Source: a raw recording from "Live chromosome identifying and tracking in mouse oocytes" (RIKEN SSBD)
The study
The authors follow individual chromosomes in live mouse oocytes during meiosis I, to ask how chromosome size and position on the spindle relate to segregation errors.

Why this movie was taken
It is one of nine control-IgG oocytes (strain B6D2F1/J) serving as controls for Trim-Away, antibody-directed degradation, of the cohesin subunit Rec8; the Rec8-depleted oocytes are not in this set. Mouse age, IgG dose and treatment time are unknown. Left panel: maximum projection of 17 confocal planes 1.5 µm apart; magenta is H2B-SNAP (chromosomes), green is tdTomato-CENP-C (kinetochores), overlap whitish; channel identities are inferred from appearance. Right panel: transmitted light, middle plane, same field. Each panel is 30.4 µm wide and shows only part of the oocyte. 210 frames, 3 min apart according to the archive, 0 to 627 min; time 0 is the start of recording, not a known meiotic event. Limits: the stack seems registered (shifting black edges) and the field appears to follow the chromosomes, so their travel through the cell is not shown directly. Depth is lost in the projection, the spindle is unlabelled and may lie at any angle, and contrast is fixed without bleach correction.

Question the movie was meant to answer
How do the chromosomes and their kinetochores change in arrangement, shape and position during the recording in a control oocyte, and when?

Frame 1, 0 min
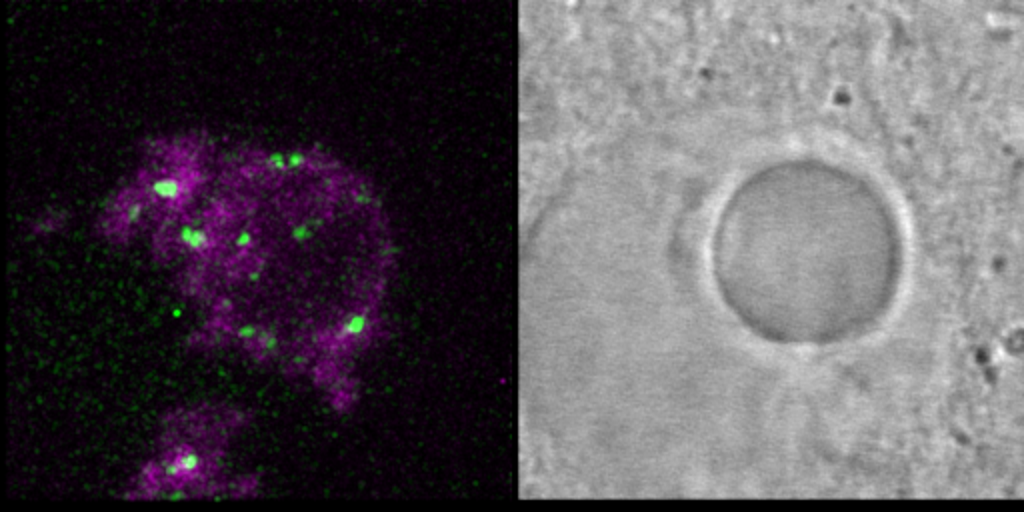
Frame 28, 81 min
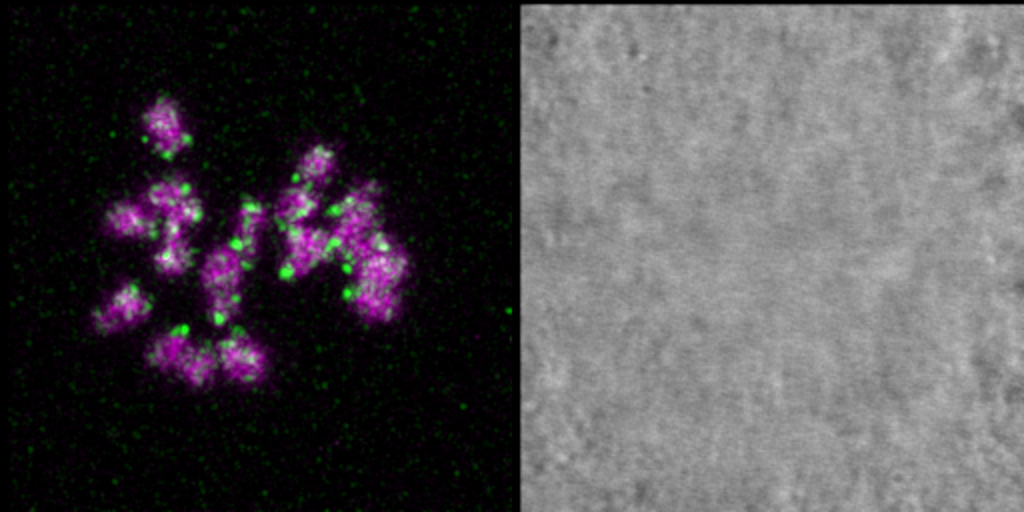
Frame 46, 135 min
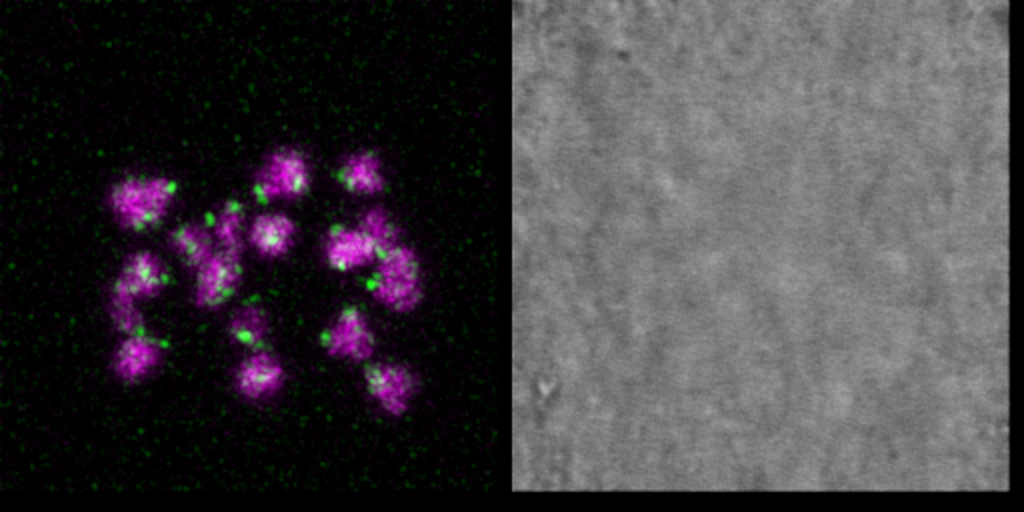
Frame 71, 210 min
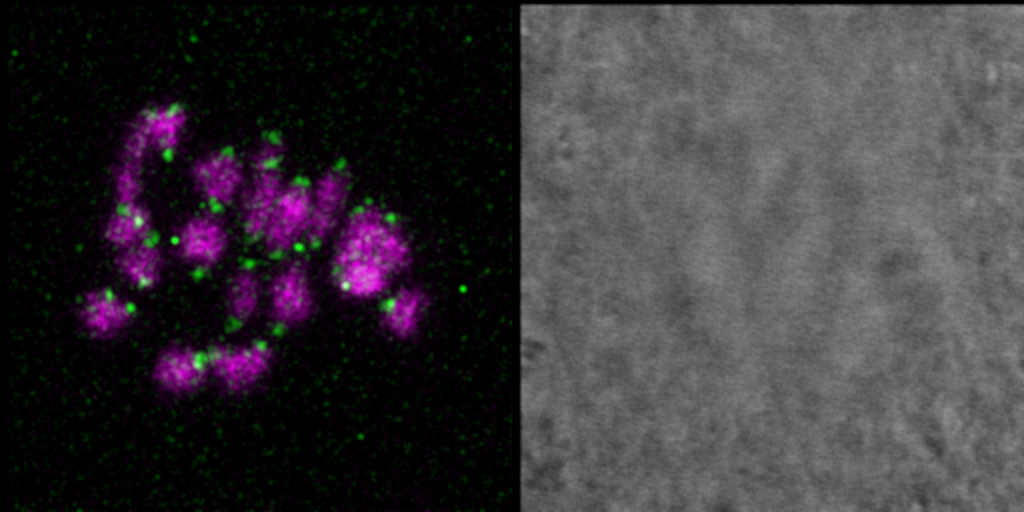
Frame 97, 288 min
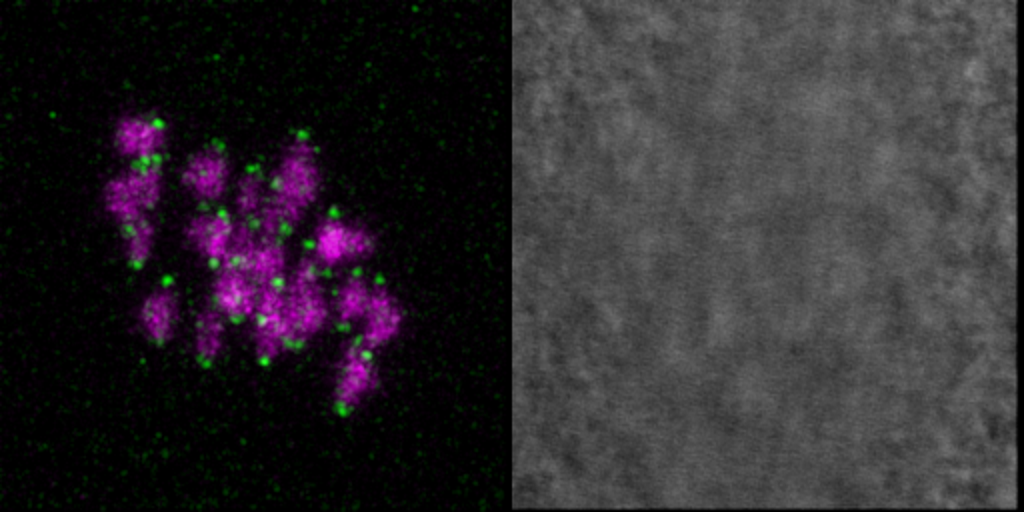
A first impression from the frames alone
CENP-C transiently coats chromosome arms in thread-like patterns. At 33 min CENP-C is no longer limited to spots: it runs as beaded, winding threads over the collapsed chromatin, including a region where H2B is comparatively weak. It still covers the arms at 51 min and then fades, leaving kinetochore spots. The notes report a threefold rise between 27 and 36 min with little H2B change, which argues against bleed-through. Released nuclear CENP-C may bind general nucleosomes or chromosome axes until cell-cycle phosphorylation or kinetochore assembly concentrates it. Excess expressed tdTomato-CENP-C could cause or exaggerate this.

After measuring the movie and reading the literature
CENP-C reporter briefly coats whole meiotic chromosomes
Minutes after the nuclear envelope of a mouse egg cell breaks down, an added fluorescent version of a centromere protein that should mark only small spots spreads over whole chromosomes, then leaves the arms over one to three hours, in all four cells examined.

What cannot be tested here comes first: whether native CENP-C does this, whether reporter dose drives it, and what it binds. No stain, dose series, mutant or axis marker exists in these files.

What is seen is consistent. CENP-C joins centromeric chromatin to the kinetochore, and its tagged form is used as a kinetochore marker. Before envelope breakdown it marks a few bright centromere clusters over a weak nuclear haze. In 4 of 4 control-IgG oocytes, green on chromatin dips for one frame and then, within about 10-15 min, covers whole chromosomes. In the main movie total green rises 2.9-fold from frame 9 to 13 while H2B is flat.

Three ordinary causes were tested in all four cells. At equal H2B brightness, green rises about three to four times and later returns, so it is not leakage from the H2B channel. Scaling the earlier arm signal by chromosome compaction accounts for only 28-39% of the peak. During the later fade, arms lose 2.8-4.2-fold, the brightest pixels 1.1-1.6-fold, so it is not bleaching. The decline lasts well beyond the 81 min given by the first reader.

Some measurements went the other way. The thread-like look is insecure: green grain is as coarse as H2B grain, it largely tracks H2B density, and its persistence is no better than at metaphase. The faintest chromatin shows little gain. My wider haze measure showed a clean loss in only 2 of 4 cells. Maximum projection, possible top-hat filtering and a contrast floor could bead the signal, hide an earlier diffuse arm pool and inflate the fold change; they do not explain arms fading while H2B stays compact.

The simplest account is general chromatin binding of released reporter, with slow release from arms. The nucleosome contact known for CENP-C and its interphase-to-mitosis mobility change in chicken cells make it plausible, not proven. Related work injects CENP-C mRNA, so surplus reporter probably makes or enlarges the effect. In three oocytes that passed anaphase I, dispersed chromosomes were not comparably coated, but the reporter was dim.

The source paper was not available. The nearest case opened is ectopic CENP-C in fly oocytes overexpressing CENP-A. A mouse study reports exogenous CENP-C at kinetochores. I found no report of this transient phase. It is a repeatable behaviour of the reporter in four oocytes, and a caution for tracking kinetochores early; a native role is a minority possibility.

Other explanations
1. H2B bleed-through: excluded; equal-H2B green triples and then returns, 4 of 4. ~1%.
2. Compaction of CENP-C already on arms, concentrated by condensation: predicted 15-22, observed 40-68. As whole cause ~5%. Nonlinear display clipping could make the prediction too low, so a contribution remains.
3. Projection, top-hat filter or contrast floor: the maximum projection favours compact over diffuse signal and overlaps kinetochores; a filter or floor can hide a diffuse pre-existing arm pool and bead a smooth one. Could produce the thread look and inflate the fold rise. Does not explain arms fading while H2B stays compact. Main cause ~8%, contributor ~50%.
4. Specific binding to chromosome axes: green is narrower than H2B at edges (frame 13: 13/69 vs 26/72), for; green tracks H2B density and has H2B-like grain, against; channel blur not matched. ~15%.
5. Tag stickiness or aggregation rather than CENP-C itself: not testable here, 10-15%.
6. IgG or Trim-Away manipulation: not testable, 4 of 4 have IgG, ~5%.
7. Kinetochore assembly alone: not enough; green >20 covers 75-91% of chromatin pixels near the peak.

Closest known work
Nearest opened: PMC10721191 (passages), Drosophila oocytes: overexpressed CENP-A (CID) spreads over meiotic chromatin and recruits CENP-C ectopically. Same: CENP-C on non-centromeric oocyte chromatin. Differs: driven by CID, not a transient phase after breakdown, fly. Left as new: the brief timing, in live mouse oocytes, without CENP-A being added.
PMC4507009 (passages): same hybrid strain (BDF1) and acquisition, 2mEGFP-CENP-C mRNA; arm coating not described in passages read.
PMC7253481 (passages): tdTomato-CENP-C mRNA as kinetochore marker in mouse oocytes; arms not described in passages read.
PMC13679647 (passages): exogenous mNG-CENP-C at kinetochores in mouse oocytes, no alignment or segregation defects from it alone; endogenous CENP-C at kinetochores at metaphase I and II. Mildly against a native arm phase, but the minutes after breakdown are not addressed in passages read.
PMC8942963 (passages): CENP-C mobile in interphase, immobile in mitosis, chicken cells; no arm coating found.
PMC5472775 (passages): the CENP-C motif contacts the H2A-H2B acidic patch; plausible route to arms, not a test.
PMC6028534 (abstract only): condensin I binds in steps including prometaphase; analogue only.

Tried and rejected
First script returned nothing; rerun at half resolution. Fine-pattern persistence, meant to show that threads are stable structures, did no better than metaphase: dropped. Depth-from-edge axis test: suggestive only, channel blur not matched. Haze outside chromatin as the marker of breakdown: clean in 2 of 4, failed in L2 and L9 with the wider mask, so the claim that haze loss comes first in all four is narrowed to a dip of green on chromatin, which is 4 of 4. Haze-versus-arm dose test: n=4, inconclusive. Re-coating in meiosis II: not seen in the dispersed stage in 3 of 3 oocytes reaching it, but reporter dim; raised signal in the anaphase cluster left unresolved.

